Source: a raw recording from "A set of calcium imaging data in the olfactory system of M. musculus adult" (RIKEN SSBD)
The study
Two-photon GCaMP imaging in living adult mice of sensory neuron cell bodies, their axon terminals in olfactory bulb glomeruli, and mitral/tufted (M/T) cells. The collection compares activity during nasal airflow (natural breathing, artificial sniffing or continuous flow) and during odors at several dilutions.

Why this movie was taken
It is one odor trial of many, not chosen for what it shows. A tracheotomized mouse, GCaMP3 in M/T cells (dendrites in glomeruli, inferred), receives octylamine 1:100 (inferred from the file label) for 12 s with artificial sniffing, one cycle per 0.6 s (inferred). Stimulus times were not recorded; odor onset at about 55 s is inferred, so offset would be near 67 s. Both panels show the same 509 x 24 µm strip, 0.66 µm per displayed pixel. Top: fluorescence in gray. Bottom: dF/F against the mean of 48-53 s, blurred by 4 µm: black no change, red to yellow to white increase, blue to cyan decrease. 264 frames, 0.106 s apart, each the mean of 3 scans, cover 48.0-75.9 s of an 81 s recording. There is no motion or bleaching correction, so drift or focus shifts can mimic signal changes.

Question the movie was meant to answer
Does fluorescence in this strip change around the odor exposure or with the sniff cycle, and if so where and when?

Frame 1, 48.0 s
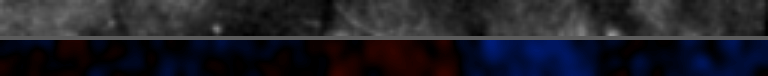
Mitral and tufted cells, the output neurons of the olfactory bulb, fill this strip with their GCaMP3-labelled dendrites, which branch in tufts inside glomeruli. In each glomerulus, axons of sensory neurons sharing one odorant receptor release glutamate onto the tufts of its M/T cells, while local interneurons inhibit both partners. Calcium entering the excited dendrites brightens GCaMP3, which lags and smooths the electrical activity. Because the mouse breathes through a tracheotomy, the artificial sniffs set nasal airflow independently of breathing. Other work shows that airflow alone can drive some sensory neurons mechanically, so glomeruli may follow the sniff before any odor arrives. The trial asks how octylamine, an amine, adds to or suppresses that activity.

The bulb is now in its pre-odor state, about 7 s before the inferred onset. Brighter, finely textured neuropil patches separated by darker gaps probably are glomeruli cut by the narrow strip. Activity is not uniform: a central patch some 85 µm wide sits slightly above its baseline mean, while its neighbour of similar width sits below. Their glomerulus-like size and sharp shared border suggest separate units at different points of a sniff-locked or spontaneous fluctuation, though one frame cannot show rhythm and tissue movement could contribute.

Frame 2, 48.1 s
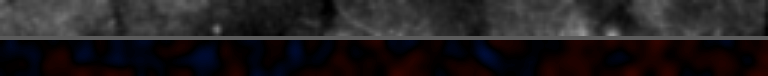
M/T tufts in the low neighbour climb back to their baseline mean within one frame, still about 7 s before the inferred odor onset, and those in the territory beyond the dark gap rise with them. They gain about 8% and 5% in 0.1 s. The central patch only slips from about 3% above baseline to about 1%, close to its frame-to-frame noise.

The shared rise could reflect calcium entering the dendrites of two glomeruli, since GCaMP3 can begin to brighten this quickly. The central patch moves too little to count as a glomerulus in the opposite phase, which weakens my earlier reading of two units out of step. Landmarks shift sideways by less than half a micrometre, so lateral movement is a poor explanation, though a change in depth cannot be measured here. A sniff-locked component must recur about every 0.6 s to be convincing.

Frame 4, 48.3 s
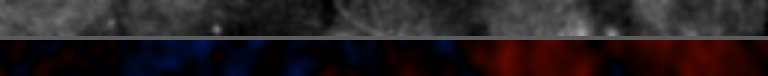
M/T tufts in two neighbouring glomerulus-sized territories at one end of the strip brighten together, about 7 s before the inferred odor onset. Both patches, each roughly 85-95 µm wide, were near baseline at 48.1 s, rose within about 0.1 s and remain raised, while the dark gap between them changes little. The rest of the strip stays near or slightly below its baseline.

This fast rise, held for two frames, suits calcium entering dendrites when sensory axons release glutamate, then clearing slowly. Octylamine is probably not yet present, so an artificial sniff exciting mechanically sensitive sensory neurons, or a spontaneous burst, could supply the drive. The simultaneous onset suggests a shared input. Landmarks such as the curved fibre and bright spots hold their places, which argues against a large sideways shift, though a small focus change could still contribute. A repeat near 48.8 s would support sniff locking.

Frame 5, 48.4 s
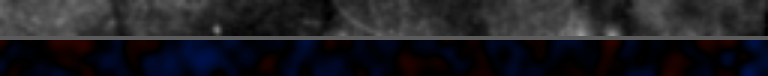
The M/T tufts in the two raised territories fall back to about their baseline mean within 0.1 s, leaving only small, mixed patches above and below it. Both territories drop together, just as they rose, by about 6-9%.

This is quick, but not too quick for calcium. Dendrites must pump the calcium out and GCaMP3 must release it, and in beating heart cells GCaMP3 signals decay in roughly 0.2 s (PMC4630588), so a small transient from one brief burst of sensory glutamate could already be fading. A shift in depth remains possible; the landmarks hold their sideways positions.

Tufts in a territory toward the opposite end stay slightly below baseline in both frames. This could be weak inhibition or reduced sensory drive, but it is too small to separate from drift. No sniff rhythm is established yet.

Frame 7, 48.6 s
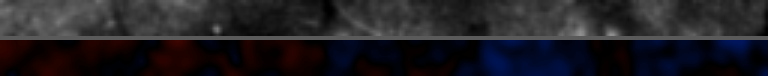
M/T tufts in the paired territories swing below their baseline mean together, still before the inferred odor onset. Both reach about 6-7% below it at 48.5 s, then begin to ease back at 48.6 s, while the gap between them stays close to baseline. With the low point at 48.0 s and the high point at 48.2-48.3 s, this completes one swing of roughly 0.5-0.6 s, about the length of a sniff.

Because the baseline average includes any sniff-evoked peaks, a dip below it would be the trough between sniffs, as dendrites clear calcium or interneurons inhibit them. The glomerulus-like borders and the unchanged gap favor that over movement.

Tufts toward the other end rise by only 1-2%, near the noise, so they need not be linked to the dip. One swing does not make a rhythm: a renewed rise near 48.8 s would favor sniff locking, although breathing or heartbeat could also recur.

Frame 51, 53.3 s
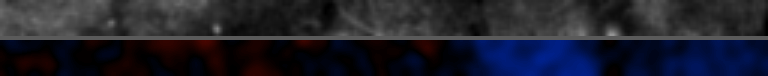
M/T tufts in the paired territories are following a steady rhythm at the inferred sniff period, about 2 s before the inferred odor onset. Since 48.2 s they have peaked nine times, one swing every 0.60 s, moving about 7-8% either side of their mean. The latest cycle is low around 52.8 s, raised by 53.0 s and low again at 53.3 s. The rest of the strip lacks this rhythm, apart from a faint echo in the gap between them.

Airflow probably excites the sensory neurons serving these two glomeruli mechanically, with calcium entering the tufts at each sniff and partly clearing before the next. In other work patterned airflow drives sensory axons in about half of all glomeruli (PMC13116878), so silent neighbours are expected. The outer territory stays raised about a frame longer, perhaps reflecting slightly different drive or calcium clearance.

Landmarks show no sideways movement at this period, and a depth movement would have to spare the adjoining fibre territory, so focus change is now a weak alternative. No lasting change in resting brightness is evident.

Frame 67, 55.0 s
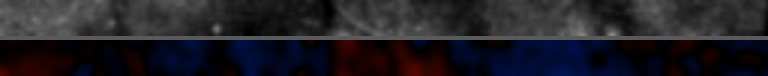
M/T tufts in the paired territories complete further swings at an unchanged pace, which makes airflow the likely driver. Both territories fall at 54.5 s, stay low at 54.6 s, recover to a modest peak at 54.8-54.9 s and drop again at 55.0 s. The troughs at 53.3 s and about 54.6 s lie two sniff periods apart, and the cycle has kept the same timing since 48 s. Such clockwork suits a ventilator-like sniff delivered through the nose better than spontaneous bursts. The outer territory again holds its signal slightly longer than its neighbour, which fits slightly different airflow drive or calcium clearance in two glomeruli.

At 55.0 s, tufts around the curved fibre rise weakly, up to the dark gap beside them, as does a patch at the far end. This coincides with the inferred odor onset, but one faint frame is not evidence of an octylamine response. Odor-driven glutamate release should raise calcium beyond these pre-odor swings and persist over successive sniffs.

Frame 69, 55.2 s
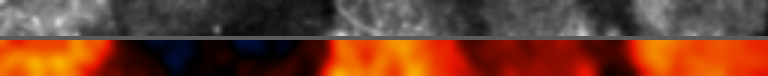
M/T tufts in three separate territories are strongly excited within about 0.2 s, close to the inferred odor onset, probably the first response to octylamine. Tufts around the curved fibre lead, and those at the far end and in the outer paired territory follow; all three climb through 55.1 and 55.2 s, well beyond the pre-odor swings. The faint rise at 55.0 s around the fibre, which I discounted, now looks like the start of this response.

Sensory axons carrying octylamine-sensitive receptors probably release glutamate together, letting calcium into the tufts of their glomeruli. The response is selective: the broad stretch between the far end and the fibre stays near baseline. The nearer paired territory, still low at 55.1 s, rises only weakly by 55.2 s, suggesting weaker or later drive, or just its next sniff-linked swing.

Fibre and bright spots hold their places while responding neuropil brightens up to sharp borders, so movement alone is unlikely. Persistence over later sniffs remains to be seen.

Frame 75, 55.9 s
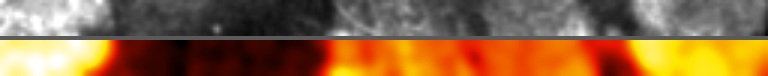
Octylamine-responsive tufts now follow different time courses, probably set by repeated sniffs. Around the curved fibre, tufts peak near 55.2 s, lose over half their rise by 55.6 s, then climb again through 55.9 s, roughly one sniff period after the first response. The nearer paired territory peaks later, at 55.4-55.5 s, so its weak start at 55.2 s meant delayed drive rather than a poor response. The outer territory dips only slightly before rising again.

Far-end tufts keep brightening almost without a dip, becoming the strongest responders. There, sensory glutamate release probably outlasts each sniff, or calcium builds up faster than dendrites clear it. Around the fibre, brief input and perhaps interneuron inhibition could let calcium fall between sniffs.

One territory falls while its neighbour rises, which argues against shared brain movement. The broad weakly responding stretch gains only faint signal, possibly scattered light from neighbouring neuropil.

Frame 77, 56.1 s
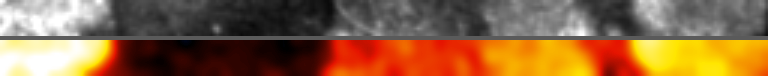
M/T tufts repeat the response sequence of the first sniff: those around the curved fibre pass their second peak at about 55.9 s and decline through 56.1 s, while the nearer paired territory keeps rising. Each follows its own first peak by roughly 0.6-0.7 s, and the fibre territory again leads by about 0.2 s or more. A repeated order strengthens the case that octylamine drive is sniff-locked, with a different delay in each glomerulus. Receptor sensitivity, odor arrival in the nose or local inhibition could set that delay; this strip cannot separate them.

Far-end tufts gain slightly and then hold, probably because sensory input or slow calcium clearance bridges the sniffs, though the display is near its ceiling there and may hide a small swing. Outer-territory tufts stay high, easing only near their outer margin. The weakly responding stretch slips back toward baseline while the far end stays bright, so light scattered from the far end alone cannot explain its earlier faint gain.

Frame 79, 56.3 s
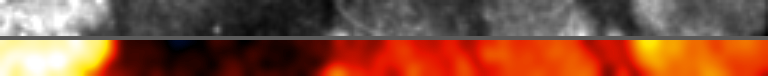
M/T tufts in both paired territories pass their second peak and lose calcium together through 56.2 and 56.3 s, probably as sensory glutamate release pauses between sniffs. The nearer territory peaked near 56.1 s, about 0.6-0.7 s after its first peak, so its delay relative to the fibre territory is repeated. Around the fibre, tufts sink only a little further and are now nearly level, roughly where the next trough would fall if the low point near 55.6 s is sniff-locked.

The outer territory falls more clearly than after the first sniff, so its response is not as sustained as I suggested. Its margin beside the dark gap stays higher, perhaps because some tufts receive stronger input or clear calcium more slowly.

Far-end tufts hold near the display ceiling while the others decline, which argues against movement of the whole field. The weakly responding stretch stays near baseline, reinforcing the selectivity of the response.

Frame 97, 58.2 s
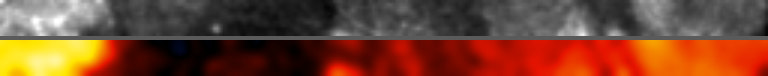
Octylamine-responsive glomeruli are separating into sustained and fading groups, about 3 s after inferred odor onset. M/T tufts around the curved fibre still follow the sniff, but with a small peak near 57.7 s and a trough at 58.0-58.1 s only about 10% above baseline, well below their near-trough level of about 30% at 56.3 s. Sensory neurons serving that glomerulus may be adapting, or local interneurons may be curbing glutamate release or the tufts themselves. A small bright structure at its margin holds more calcium, perhaps a separate dendrite or cell body.

The paired territories still reach strong peaks around 57.8-57.9 s, three sniff periods after the nearer one's peak near 56.1 s. They fall by 58.1 s and the outer one starts recovering at 58.2 s, with the fibre territory still leading slightly.

Far-end tufts have lost about a third of their rise but remain the strongest responders. They now swing with the paired territories, falling between 57.9 and 58.1 s and turning up by 58.2 s, so sniff-locked input reaches this glomerulus too and the display ceiling probably hid it. Such unequal decline argues against uniform bleaching, although local focus drift remains possible. The weakly responding stretch stays near baseline.

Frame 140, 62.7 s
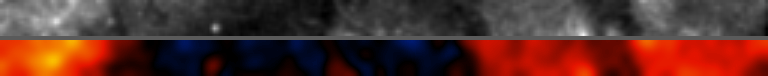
Octylamine-responsive glomeruli have diverged further by about 7.7 s after inferred odor onset. M/T tufts around the curved fibre have lost nearly all their response: apart from weak signal at the margin, they sit at or slightly below baseline. A faint rise at 62.3-62.4 s, about 0.2 s before the paired territories peak, hints that some sniff-linked drive survives. Far-end tufts have also lost more than half of their peak calcium rise but stay clearly raised.

The paired territories still follow the sniff, with a trough near 62.3 s and a peak at 62.5-62.6 s. Continued swings there argue against a general loss of airflow or odor delivery. Adaptation of particular sensory neurons, or stronger local inhibition, probably explains the unequal fading; in other work, habituation of these glomeruli to a long odor was traced mainly to the sensory neurons in the nose (PMC4585128).

Far-end tufts keep swinging in step with the paired territories, by roughly 10% of baseline fluorescence against nearly 20% there. The weakly responding stretch dips slightly below baseline too; inhibition is possible, but bleaching or a slow drift of about 1 µm seen in the landmarks could produce so small a shift.

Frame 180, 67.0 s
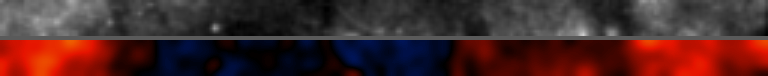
Octylamine-driven activity persists but has weakened unevenly by the inferred odor offset, about 12 s after onset. M/T tufts in the nearer paired territory have faded most since 62.7 s. Their calcium signal falls almost to baseline near 66.6 s, recovers to a smaller peak at 66.8-66.9 s and is already dropping at 67.0 s. The outer territory reaches about its earlier peak level and stays clearly raised between sniffs, so the pair, similar earlier, has separated. Far-end tufts keep losing signal and now barely exceed the outer territory.

The nearer glomerulus's sensory neurons may be adapting, or interneurons may be curbing their glutamate release; its remaining swing could be partly airflow-driven, as before odor. A loss of odor supply should weaken the outer territory too.

Around the curved fibre, tufts stay slightly below baseline, easing faintly upward at 66.7-66.8 s. Inhibition could hold them there, but the weakly responding stretch is also low, so bleaching or focus drift remains plausible. No offset response is evident yet.

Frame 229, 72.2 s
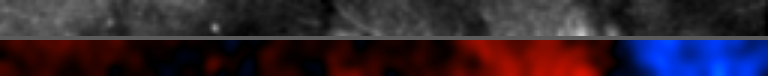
M/T tufts have left the odor-driven state by about 5 s after the inferred offset, and the paired territories have moved in opposite directions. Outer-territory tufts lose their calcium signal within about a second of 67.0 s, crossing below baseline near 67.3 s, and then sit flat at about 20% below it with no swing. Nearer-territory tufts keep swinging once per sniff with unchanged timing until about 70 s while their mean climbs to about 20% above baseline; by 71-72 s that swing has nearly vanished. Far-end tufts fall over the same second after 67 s, hold a small residue until about 70.5 s and are almost back to baseline.

Loss of octylamine probably ends glutamate release onto the far-end and outer tufts. Airflow evidently still reached the nose for several sniffs, because the nearer glomerulus kept time, so stopped sniffing cannot explain the first seconds of the outer silence. The deficit also lies well below the troughs between pre-odor sniffs, so tonic drive must have fallen as well. Sensory neurons left unresponsive by the long exposure, or post-odor inhibition, could do this. In other work, suppressed M/T calcium nearly always came with suppressed glutamate input (PMC8059884), which favors reduced sensory release.

The nearer territory's elevation could be rebound or release from inhibition, so adaptation need not explain its earlier fading. Tufts around the curved fibre rise from about 4% below baseline to about 6% above between 67.4 and 68.0 s, before settling slightly above it. That recovery weakens the case for bleaching, though landmarks are also drifting back, so position may contribute.

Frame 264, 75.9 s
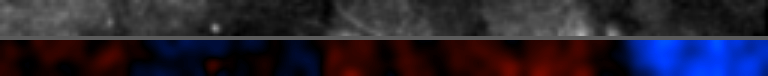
M/T tufts in the outer territory remain about 20% below baseline some 9 s after the inferred odor offset, while the nearer territory has resumed its rhythm. Nearer-territory tufts are only slightly raised at 75.3 s, climb to a peak at 75.5 s, nearly as high as at 72.2 s, and sink almost to baseline by 75.8 s. Earlier peaks near 73.7 and 74.9 s fit the same 0.6 s cycle, so airflow is probably driving them again, at about half the pre-odor strength. The peaks now fall about 0.2 s later in the cycle than they did before and during the odor. Sensory drive or local inhibition may have changed this glomerulus's timing, or the sniff delivery itself may have shifted.

The outer tufts show no matching swing. If sniffing continues, loss of airflow cannot explain their deficit. Reduced sensory release after strong odor drive, or long-lasting inhibition, is plausible. A slow local focus shift is less likely, because the adjoining gap and its bright spots stay near baseline and landmarks there lie within about 1 µm of their starting positions.

Far-end and fibre-territory tufts stay marginally above baseline and the weakly responding stretch slightly below, with no renewed odor-sized response. The recording ends before the outer glomerulus recovers.

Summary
In each glomerulus, sensory axons carrying one receptor type release glutamate onto M/T tufts, while interneurons restrain both; GCaMP3 reports the resulting dendritic calcium. Before odor (48-55 s), tufts in the paired territories swing together by about 7-8% either side of their mean every 0.60 s, probably because nasal airflow excites their sensory neurons; the other territories lack this rhythm. From about 55.0-55.2 s, tufts in four glomerulus-sized territories are excited, probably by octylamine, while a broad stretch beside the far-end territory stays near baseline. The fibre territory leads and the nearer paired territory follows, an order repeated on later sniffs. Far-end tufts peak near 56-56.5 s, then decline over about 10 s, with ripples of 0.6 s visible from about 57 s as the signal leaves the display ceiling. Fibre-territory tufts are back at baseline by about 61-62 s. The paired territories also fade but keep swinging to 67 s, the outer one more strongly. After about 67.0 s, far-end tufts fall over roughly a second, leaving a small residue until about 70.5 s, and outer tufts drop to about 20% below baseline, where they stay, without rhythm, through 75.9 s. Nearer tufts keep the sniff rhythm to about 70 s, nearly lose it, and resume it after 73 s.

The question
The movie answers yes for both odor and sniffing, although stimulus times were not recorded. Fluorescence rises in the far-end, fibre and both paired territories from 55.0-55.2 s, is strong at 55.9 s and has separated by territory at 58.2 s. Far-end and outer signals fall from about 67.0 s, matching the inferred 12 s exposure. Sniff-period modulation is clear before odor in the paired territories and during odor in all four. In the nearer territory the cycle keeps the same timing, to within about 0.02 s, from 48 s to 70 s, so the pre-odor and odor swings are one rhythm. Landmarks show no sideways movement at that period. In three repeat trials the same rhythm appears, and the first odor response begins at nearly the same point of the pre-odor cycle although its clock time differs by up to half a second, as expected if both follow nasal airflow. Depth movement was not measured, and slow drift of about 1 µm could explain the smallest changes, such as the slight dip in the weakly responding stretch.

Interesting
1. Neighbouring glomeruli peak at different delays after the same probable sniff; the nearer territory trails the fibre territory by about 0.15-0.2 s, in this and three repeat trials. Receptor sensitivity or local inhibition could set this timing. I am confident of the order, not the cause. Test: record sniff valve times, vary concentration, and image sensory terminals alongside M/T tufts.

2. Responses fade at unequal rates: fibre tufts vanish by about 61-62 s, while between 56-57 s and 65-67 s the far-end and nearer tufts keep roughly a quarter of their rise and outer tufts over a third. This could be receptor adaptation, as found for longer exposures in other work (PMC4585128), or presynaptic inhibition. I am confident of the difference, which uniform bleaching cannot produce. Test: image terminals while blocking GABA-B receptors, with a motion reference.

3. After odor, outer tufts lose both their sniff rhythm and their resting signal for at least 8 s, while their neighbour is raised and still keeps time. The same pattern follows odor in three repeat trials, with outer tufts about 17-23% below baseline, so chance focus drift is unlikely. When the nearer rhythm returns after 73 s it lies about 0.2 s later in the cycle, again in all four trials. Sensory neurons silenced by long exposure, or lasting inhibition, could explain the outer deficit; suppressed glutamate input usually accompanies suppressed M/T calcium (PMC8059884). I am fairly confident of the events, not of the cause. Test: image sensory terminals through the offset, add no-odor controls and longer recordings, and record airflow.

